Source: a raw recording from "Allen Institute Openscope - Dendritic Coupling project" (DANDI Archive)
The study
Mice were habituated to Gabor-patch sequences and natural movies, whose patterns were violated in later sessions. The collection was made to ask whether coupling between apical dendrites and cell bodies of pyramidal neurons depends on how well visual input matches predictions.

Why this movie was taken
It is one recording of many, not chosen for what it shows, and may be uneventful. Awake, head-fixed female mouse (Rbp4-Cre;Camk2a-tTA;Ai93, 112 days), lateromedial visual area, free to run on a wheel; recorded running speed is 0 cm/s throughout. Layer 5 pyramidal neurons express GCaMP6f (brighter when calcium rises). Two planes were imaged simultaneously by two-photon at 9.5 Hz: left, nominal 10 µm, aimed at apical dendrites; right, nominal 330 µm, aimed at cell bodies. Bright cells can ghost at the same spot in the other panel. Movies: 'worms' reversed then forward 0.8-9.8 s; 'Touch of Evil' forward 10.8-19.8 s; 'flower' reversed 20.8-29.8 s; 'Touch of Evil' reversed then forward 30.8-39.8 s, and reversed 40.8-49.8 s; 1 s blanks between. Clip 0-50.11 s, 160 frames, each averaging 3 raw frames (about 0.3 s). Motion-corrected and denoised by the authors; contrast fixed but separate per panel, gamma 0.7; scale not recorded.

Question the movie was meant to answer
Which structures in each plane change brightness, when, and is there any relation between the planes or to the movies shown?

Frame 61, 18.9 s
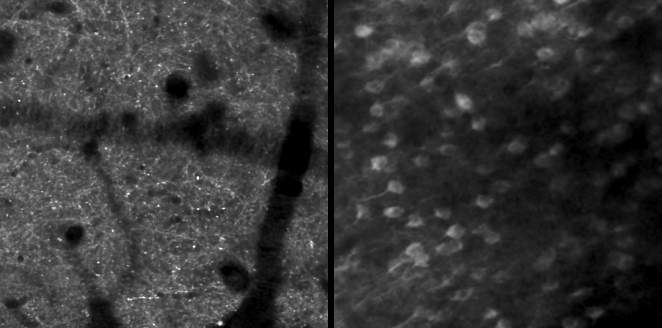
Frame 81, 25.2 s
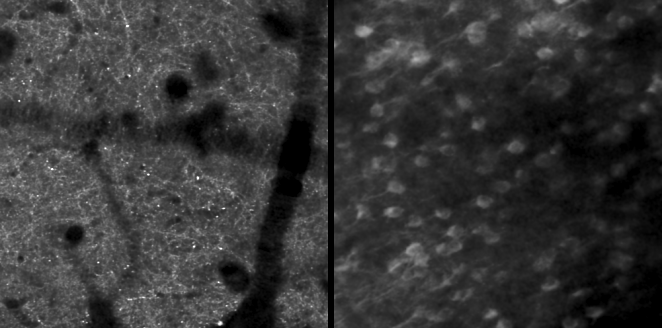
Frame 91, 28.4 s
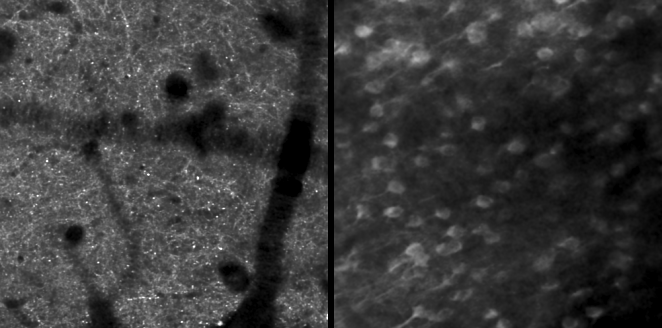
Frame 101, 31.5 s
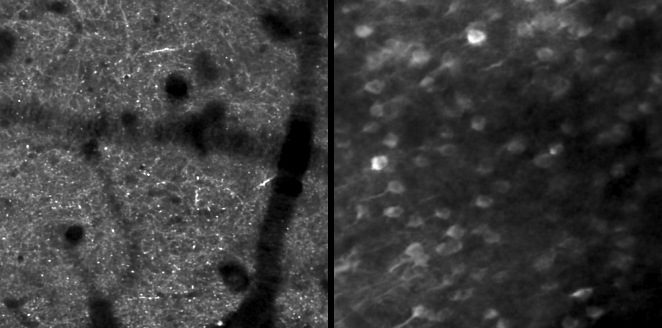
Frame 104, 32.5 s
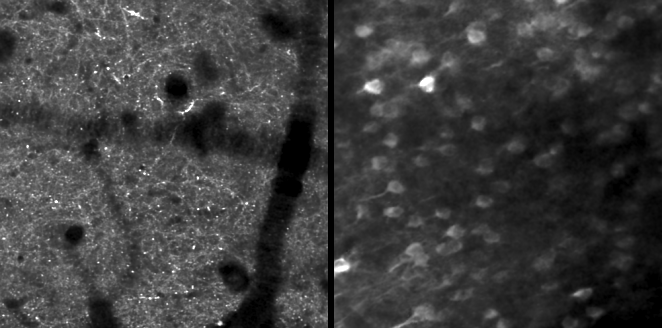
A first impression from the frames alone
A tuft dendrite's three events all fall near one movie scene. Seen in the frames and notes: this dendrite starts faintly at 17.6 s and peaks at 18.0 s (7.2 s into forward play), then fires at 33.1 s (2.3 s into the segment that starts reversed) and 42.9 s (2.1 s into reversed play). Mirrored, the last two correspond to about 6.7 and 6.9 s of forward play. Forward and reversed times sum to 9.3-9.5 s. A fixed response delay should make that sum slightly longer than the 9 s movie, by twice the delay, so the small excess is what a visual response predicts. The dendrite is not reported active in the other two movies. Inference: an extended calcium event in a layer 1 branch may be recruited by visual content, either through its own input or because its soma is driven. Three events in one dendrite chosen afterwards could still match by chance.

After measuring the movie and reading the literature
A dendrite lights three times near one scene
One branched nerve-cell process near the brain surface lit up exactly three times in 50 s, once in each of three showings of one film clip and each time near the same scene (one forward, two reversed), which fits an ordinary visual response but rests on three events and a single forward showing.

Two limits come first. This dendrite had one forward trial, and no other recording shows it, so reliability cannot be tested. The forward-reverse mirror relation is also not significant among cell bodies in the same movie.

The branch itself is real. A Y-shaped process at the top of the superficial plane brightens exactly three times, at 17.96, 33.09 and 43.17 s, with z scores of 37, 54 and 44, and is otherwise silent. Stem and arms peak together. Motion and cross-plane bleed are far too small to explain it, and averaging three raw frames only blurs timing. Denoising was not checked against raw data.

The events occupy 3 of 3 'Touch of Evil' presentations and 0 of 2 of other clips. Half-rise is 6.92 s into forward play and 2.10 and 1.92 s into the two that begin reversed. Mirrored, all lie near 7 s. The reader's delay argument fails: half-rise sums are 9.02 and 8.84 s, peak sums about 9.5 s.

Among 30 separate superficial structures, one does this; chance across all 30 is 0.1-0.8% depending on the null, though the windows were set after seeing the events. Cell bodies show that film-locked activity exists here: 7 of 10 repeat their phase across the two reversed-start presentations (1.35 expected, p=0.0005), against 2 of 26 between different clips. Mirror matches are 2 of 7 and 3 of 7 (p=0.30, 0.18), near the 6 of 26 between different clips. Elsewhere mirror matching appears in 15984290 (4 of 9, p=0.03, uncorrected) and not in 15985815. In 15985468 different clips share phase unusually often (8 of 27 somata, 7 of 15 superficial), a warning that common timing can have other causes.

The likeliest account is an ordinary response to scene content in either direction (about 0.6), followed by chance (0.18), a response to reversed play only (0.13) and arousal or eye movement (0.07). The claim covers this one branch; it is not a rule for tuft dendrites.

The mechanism is untested. Synchronous arms fit the tuft-wide signals known for layer 5 (PMC6974354). No imaged soma has all three events, perhaps because the parent lies out of field, so a local layer 1 origin is neither shown nor excluded.

The record reports no result, and no paper on the dandiset was found. Movie-fields to this film that survive scrambling in visual cortex are known (PMC10619982). What remains new is a single dendritic example with reversed play, which the full session's repeats could confirm or dismiss.

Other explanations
1. Chance match picked afterwards: about 0.18. For: 3 events, one forward trial, post hoc windows, weak mirror result in the field. Against: field-corrected chance of 0.1-0.8%.
2. Response about 2 s into reversed 'Touch of Evil' only, the forward event being coincidental: about 0.13. For: the reversed-reversed repeat is the best-supported part. Against: leaves the 18.0 s event unexplained. A general response to reversal is opposed by silence in reversed-start 'worms' (1 presentation) and reversed 'flower' (1 presentation).
3. Arousal or eye movement: about 0.07. For: plane mean high at 33-34 s with a small peak near 43 s; pupil and gaze not available; same-phase matches between different clips in 15985468 show that shared timing can have other causes. Against: no comparable peak at 18 s; the dendrite is silent at other plane peaks (7.6, 29, 50 s); running speed 0.
4. Motion, denoising or ghost: about 0.02 (measurements in observation_details).
Mechanism, untested: soma-driven or locally generated. All arms fire together, and a distant segment at x 199, y 41 correlates with the branch (r up to 0.96): tuft-wide signal or co-tuned neighbour. No detected soma has all three events; the best, x 248, y 293, r=0.74, has z 2.1, 27.4 and 21.9 at the three times and an extra event at 31.5 s. The parent may be out of field (inference).

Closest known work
Nearest opened: PMC10619982 (passages): neurons in mouse visual areas fire in restricted 'movie-fields' of a 'Touch of Evil' clip, and visual-cortical selectivity survives a scrambled frame order. Same: film-locked firing that tolerates altered order. Differs: Neuropixels spikes, not dendrites; the passages found describe scrambled, not reversed, playback. Left as new: one LM superficial branch whose 3 events lie near one scene in both directions, n=1.
PMC8397750 (passages): V1 cells respond to natural movies in sparse, precise episodes. Differs: cell bodies; no reversed playback in passages found.
PMC6974354 (passages): layer 5 tuft transients in V1 are mostly tuft-wide and coupled to the soma. Same: arms synchronous. Differs: gratings; soma identified.
PMC10860604 (passages): V1 apical dendrites and somata under violated patterns; states that dendritic calcium mixes back-propagating spikes and local events.
PMC11933010 (abstract opening only): superior colliculus and natural movies.

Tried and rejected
Time-bin population correlation: no forward-reverse mirror peak passed the identity-shuffle threshold; the RF-R diagonal for somata peaked at zero lag, z 3.0 against 2.9; superficial structures peaked near zero lag (-0.3 s) but at z 2.1 against 2.8, not significant.
First count without merging duplicate regions gave soma mirror p=0.065 and 0.16; merging weakened it to 0.30 and 0.18, and the merged figures are used.
Turn point of the 'reversed then forward' segment by sliding correlations: inconclusive, so whether the scene was shown again near 38 s is unknown; the dendrite was quiet then (max z 2.9 from 34.3 to 40.5 s), which would count against the reading if it was.
Matching the dendrite to a soma, including lags: none with all three events.
rec_15985745 and rec_15984370 (blank and Gabors) not opened: different fields. Superficial plane of 15984290 gave only 4 regions, so its null is uninformative.
Selection-corrected chance was added after the first draft.

